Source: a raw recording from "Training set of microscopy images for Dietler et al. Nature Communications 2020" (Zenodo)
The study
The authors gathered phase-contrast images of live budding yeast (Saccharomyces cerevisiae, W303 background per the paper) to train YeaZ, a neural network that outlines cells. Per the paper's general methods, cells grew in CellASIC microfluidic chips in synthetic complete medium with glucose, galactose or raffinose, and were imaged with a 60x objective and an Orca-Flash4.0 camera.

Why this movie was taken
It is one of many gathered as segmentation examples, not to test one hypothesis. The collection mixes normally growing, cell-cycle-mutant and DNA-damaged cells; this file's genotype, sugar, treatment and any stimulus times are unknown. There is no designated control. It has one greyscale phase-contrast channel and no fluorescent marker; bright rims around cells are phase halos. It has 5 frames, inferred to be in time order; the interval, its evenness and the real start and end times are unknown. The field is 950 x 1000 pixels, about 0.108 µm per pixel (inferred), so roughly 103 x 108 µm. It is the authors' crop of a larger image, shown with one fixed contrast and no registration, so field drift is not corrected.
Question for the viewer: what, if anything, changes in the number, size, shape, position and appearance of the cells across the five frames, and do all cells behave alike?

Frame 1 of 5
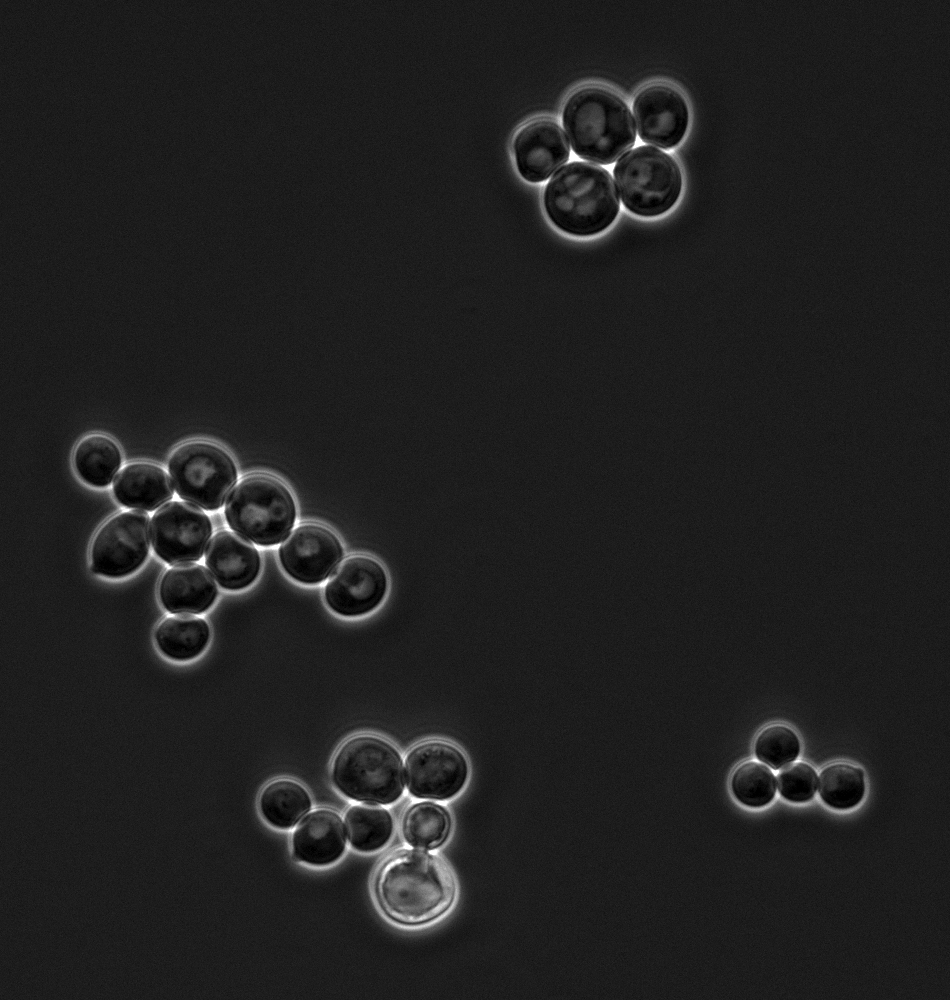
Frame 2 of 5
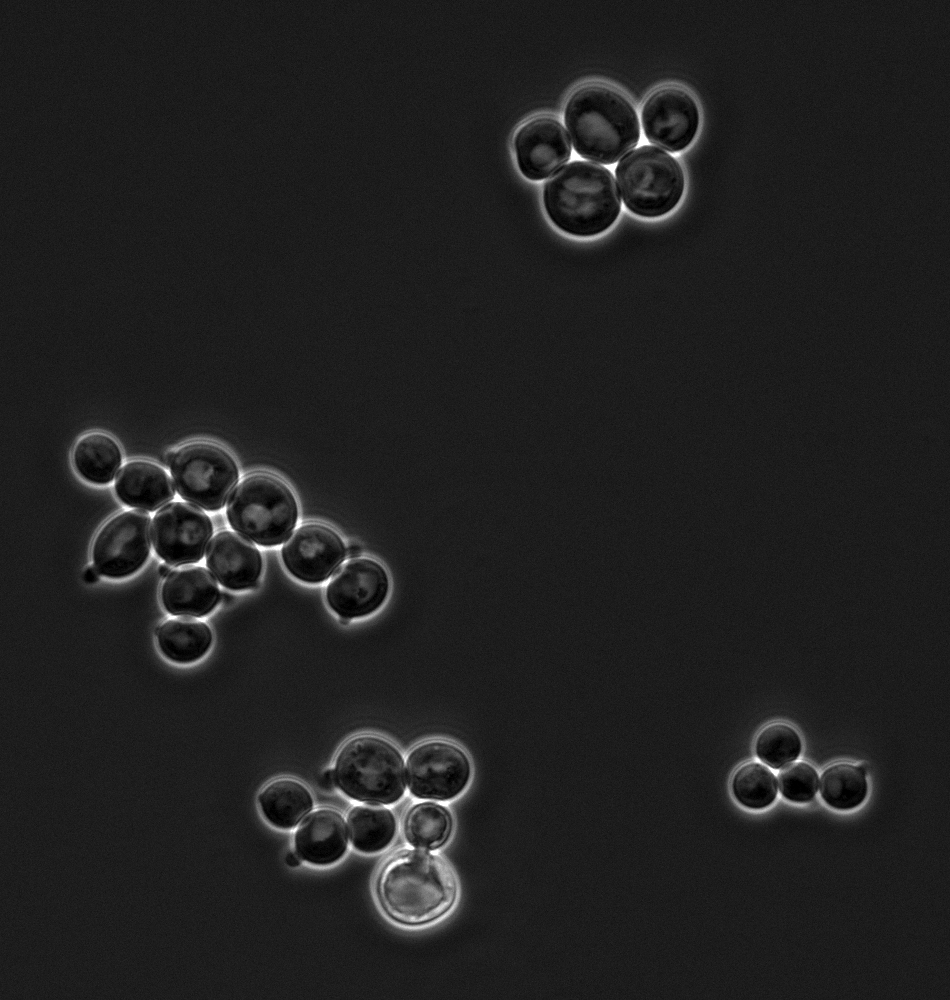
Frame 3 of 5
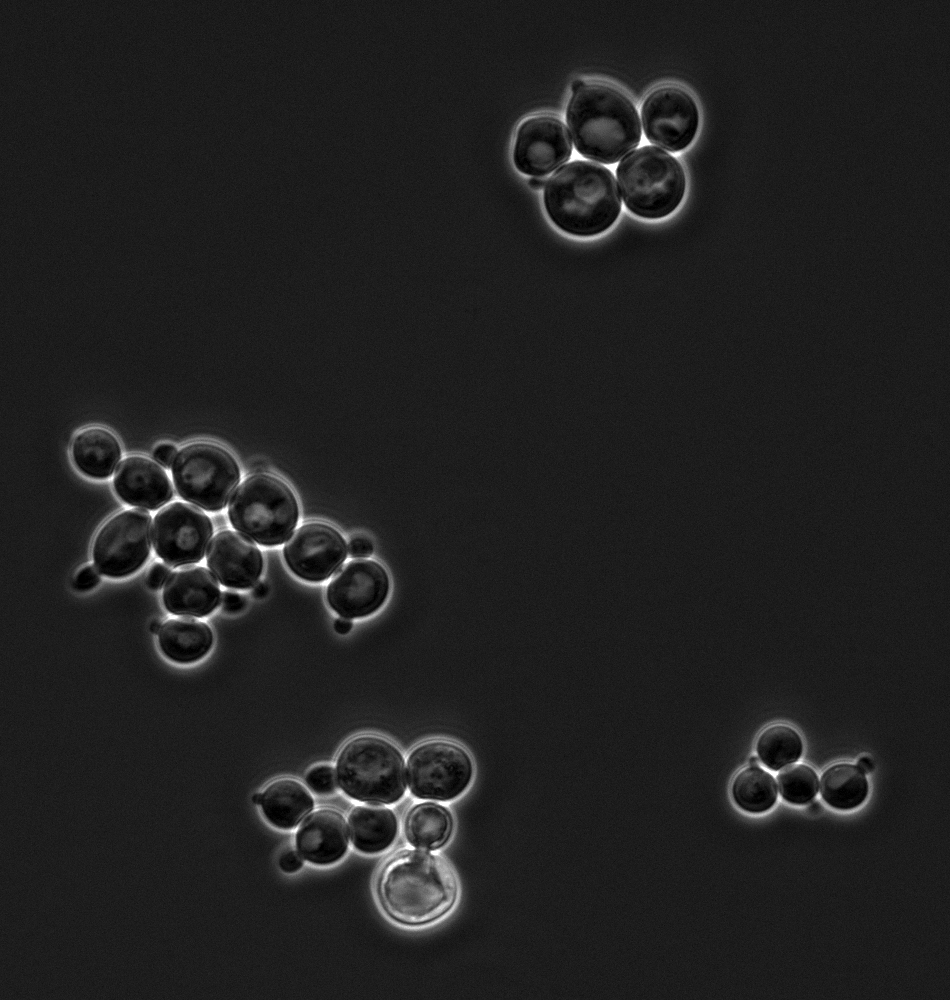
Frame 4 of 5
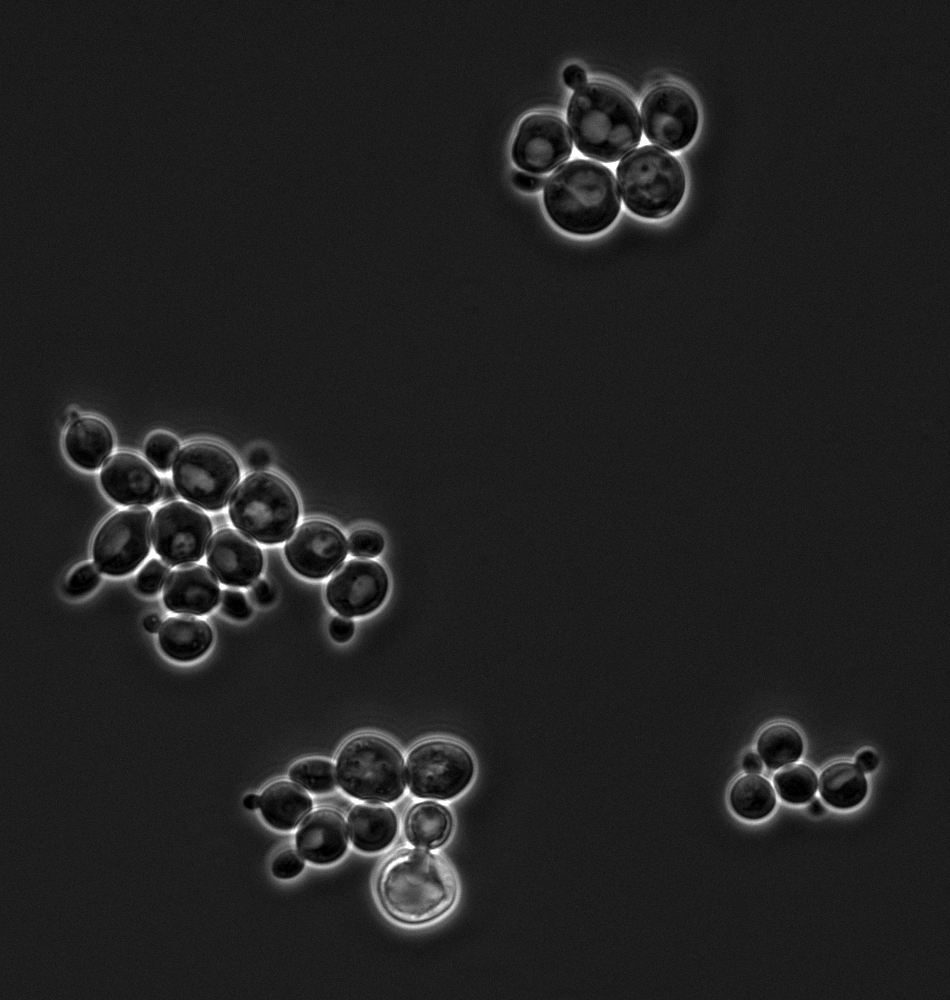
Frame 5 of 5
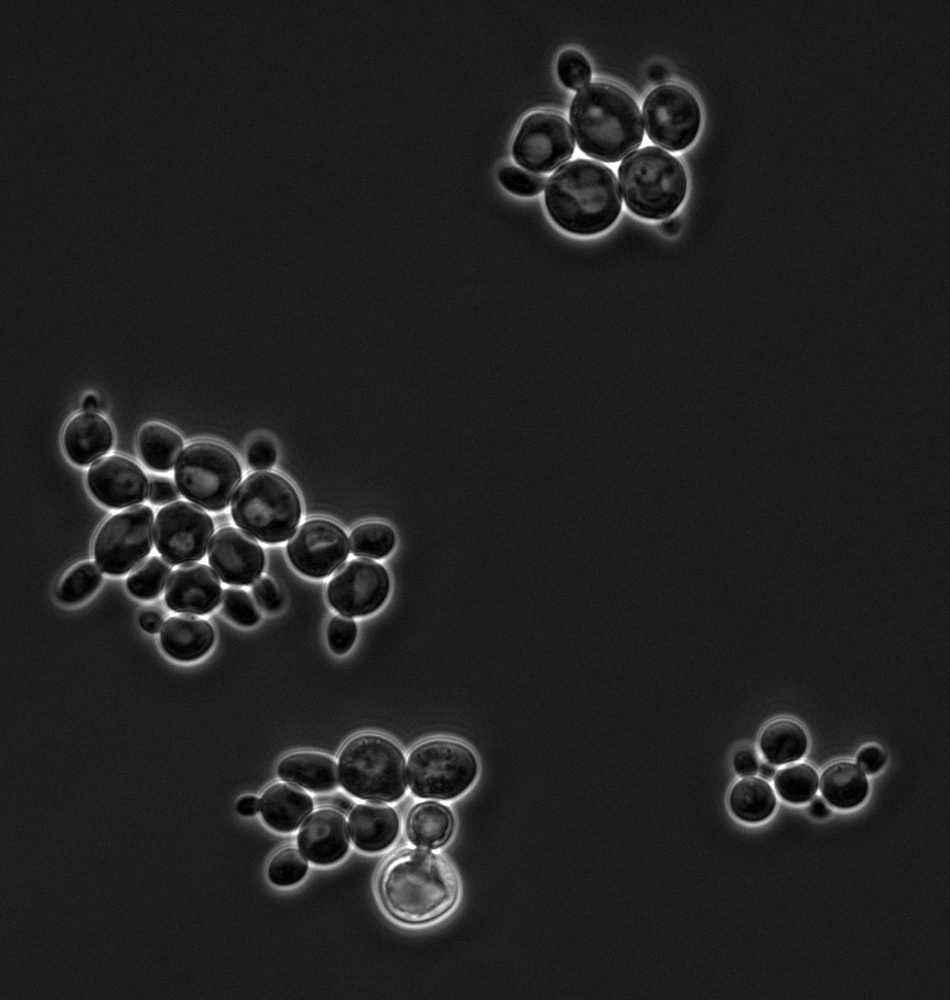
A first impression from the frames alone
One near-synchronous first budding wave from almost unbudded cells. In frame 1 almost none of the 25 intact cells carries more than a pointed tip, yet by frame 5 about 23 buds are visible, and no second bud or separation is evident. An asynchronous growing culture would normally start with many buds of all sizes. Separate colonies enter the wave together, so a shared cue such as release from G1 arrest, sugar addition or fresh medium is more likely than chance. Treatment and interval are unknown, so the cue is inference.

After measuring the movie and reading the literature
Unbudded yeast cells start budding in one wave
In one microscope field nearly all yeast cells start without buds and, over five frames, 23 of 25 (57 of 62 with neighbouring crops) come to show a bud, as if they had all been held back and then let go; what held them back was not recorded.

What is untested comes first: there are no earlier frames, no uncropped field, no recorded treatment or interval, no cell-cycle marker and no asynchronous control. The cause below is therefore inference.

What is seen: of 25 intact cells in four colonies, 3 have a pointed tip in frame 1 and none has a sizeable bud; by frame 5, 23 show a bud. No bud separates. Two more crops, probably of the same field, go from 1 to 19 of 21 and from 2 to 15 of 16 cells. Together that is 6 to 57 of 62 cells, with 7 of 7 colonies rising (sign p=0.016). Treating every uncertain bud as absent still gives 6 to 46 of 62; counting every pointed outline in frame 1 gives 11 of 62. Focus and drift are stable and buds grow steadily, so imaging did not produce this.

Excerpting could matter. Five frames and chosen crops do not show what came before, and a recording begun or cut at an unbudded moment would look like this. Nor does low initial budding alone prove a cue: 3 of 25 fits a culture with 20% budded cells (p=0.23), and so does the generous pooled count (p=0.40). Stronger is the rise to 92% without division. Once it begins, about 0.42 of unbudded cells bud per interval; even one earlier interval at that rate would have left more buds than seen (p from 3e-8 to 2e-4 by scoring choice, assuming independent cells).

The wave is loose. First buds spread over all five frames, five cells never bud visibly, and the top colony has none until frame 3. Colony differences (p=0.23) and cell size (p=0.27) do not explain timing. 'A shared onset, then a spread' is safer than 'near-synchronous'.

A shared history holding cells in G1 is the best reading, about 80%. Release of a cln1-3 deletion MET3pr-CLN2 arrest leads, because the source paper uses such cells, but nothing ties this file to that strain. Refeeding and a previous synchronous mitosis remain open.

The text read of the source paper does not report this wave; supplements were unavailable. The nearest paper opened, PMC2194624, already shows microcolonies budding together after a CLN2 pulse with markers; PMC2797597 follows single cells. Nothing biologically new is left. The observation is real, the cue unproven, the interest low.

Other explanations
1) Re-entry from starvation, or fresh medium or sugar, about 20%. For: also gives unbudded cells and a spread first wave. Against, weakly: cells are not uniformly small. First-bud timing does not follow size (rho -0.14, p=0.27, n=62; rho -0.06, p=0.67, n=50), but this does not separate it from cyclin release.
2) Synchronous previous mitosis, such as cdc20 release, then a shared G1, about 10%. For: cdc20 cells are in the collection, and the unbudded phase after such a release is variable, like the spread here. Against: no division is recorded, but no earlier frame exists.
3) No external cue: slow asynchronous culture, kin synchrony, or authors' choice of frames or crops, about 20%. For: few frames and chosen crops; low initial budding alone is not improbable. Against: 7 of 7 colonies rise to at least 80% by the best count.
4) Pheromone arrest and release, about 5%. Against: no mating projections in frame 1.
5) Defocus, drift or reversed order, under 1%: a check and steady bud growth.

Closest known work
Nearest, PMC2194624 (opened): cln1,2,3 MET3pr-CLN2 yeast in a flow cell, blocked with methionine and pulsed without it, bud together over repeated cycles and get larger. Same: a microcolony of unbudded cells budding together. Differs: trigger, genotype, timing and Whi5/septin markers are known there. Left as new here: nothing of biological substance.
PMC2797597 (passages opened): same strain type, short CLN2 pulses; some cells bud, some stay blocked. Differs: dose-response design.
Search results only, not opened: PMC4016136 (model of periodic CLN2 synchronisation); PMC13721752 (optogenetic Cln2); PMC8594939 (quiescence entry).

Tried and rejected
First automatic watershed merged touching cells; replaced by hand-seeded outlines, which still clip some cells (c3) and include a bright gap on c10. Size dependence of bud timing: rho -0.14, p=0.27; others only -0.20, p=0.24; without top colony -0.23, p=0.08; unambiguous cells -0.06, p=0.67. Colony differences: not significant. Automatic bud length failed in six of 14 buds. A '0 of 7 colonies' probability in a check was dropped: five of seven colonies do have a tip in frame 1. Real time cannot be recovered. The cited Rahi 2016 paper was not found.

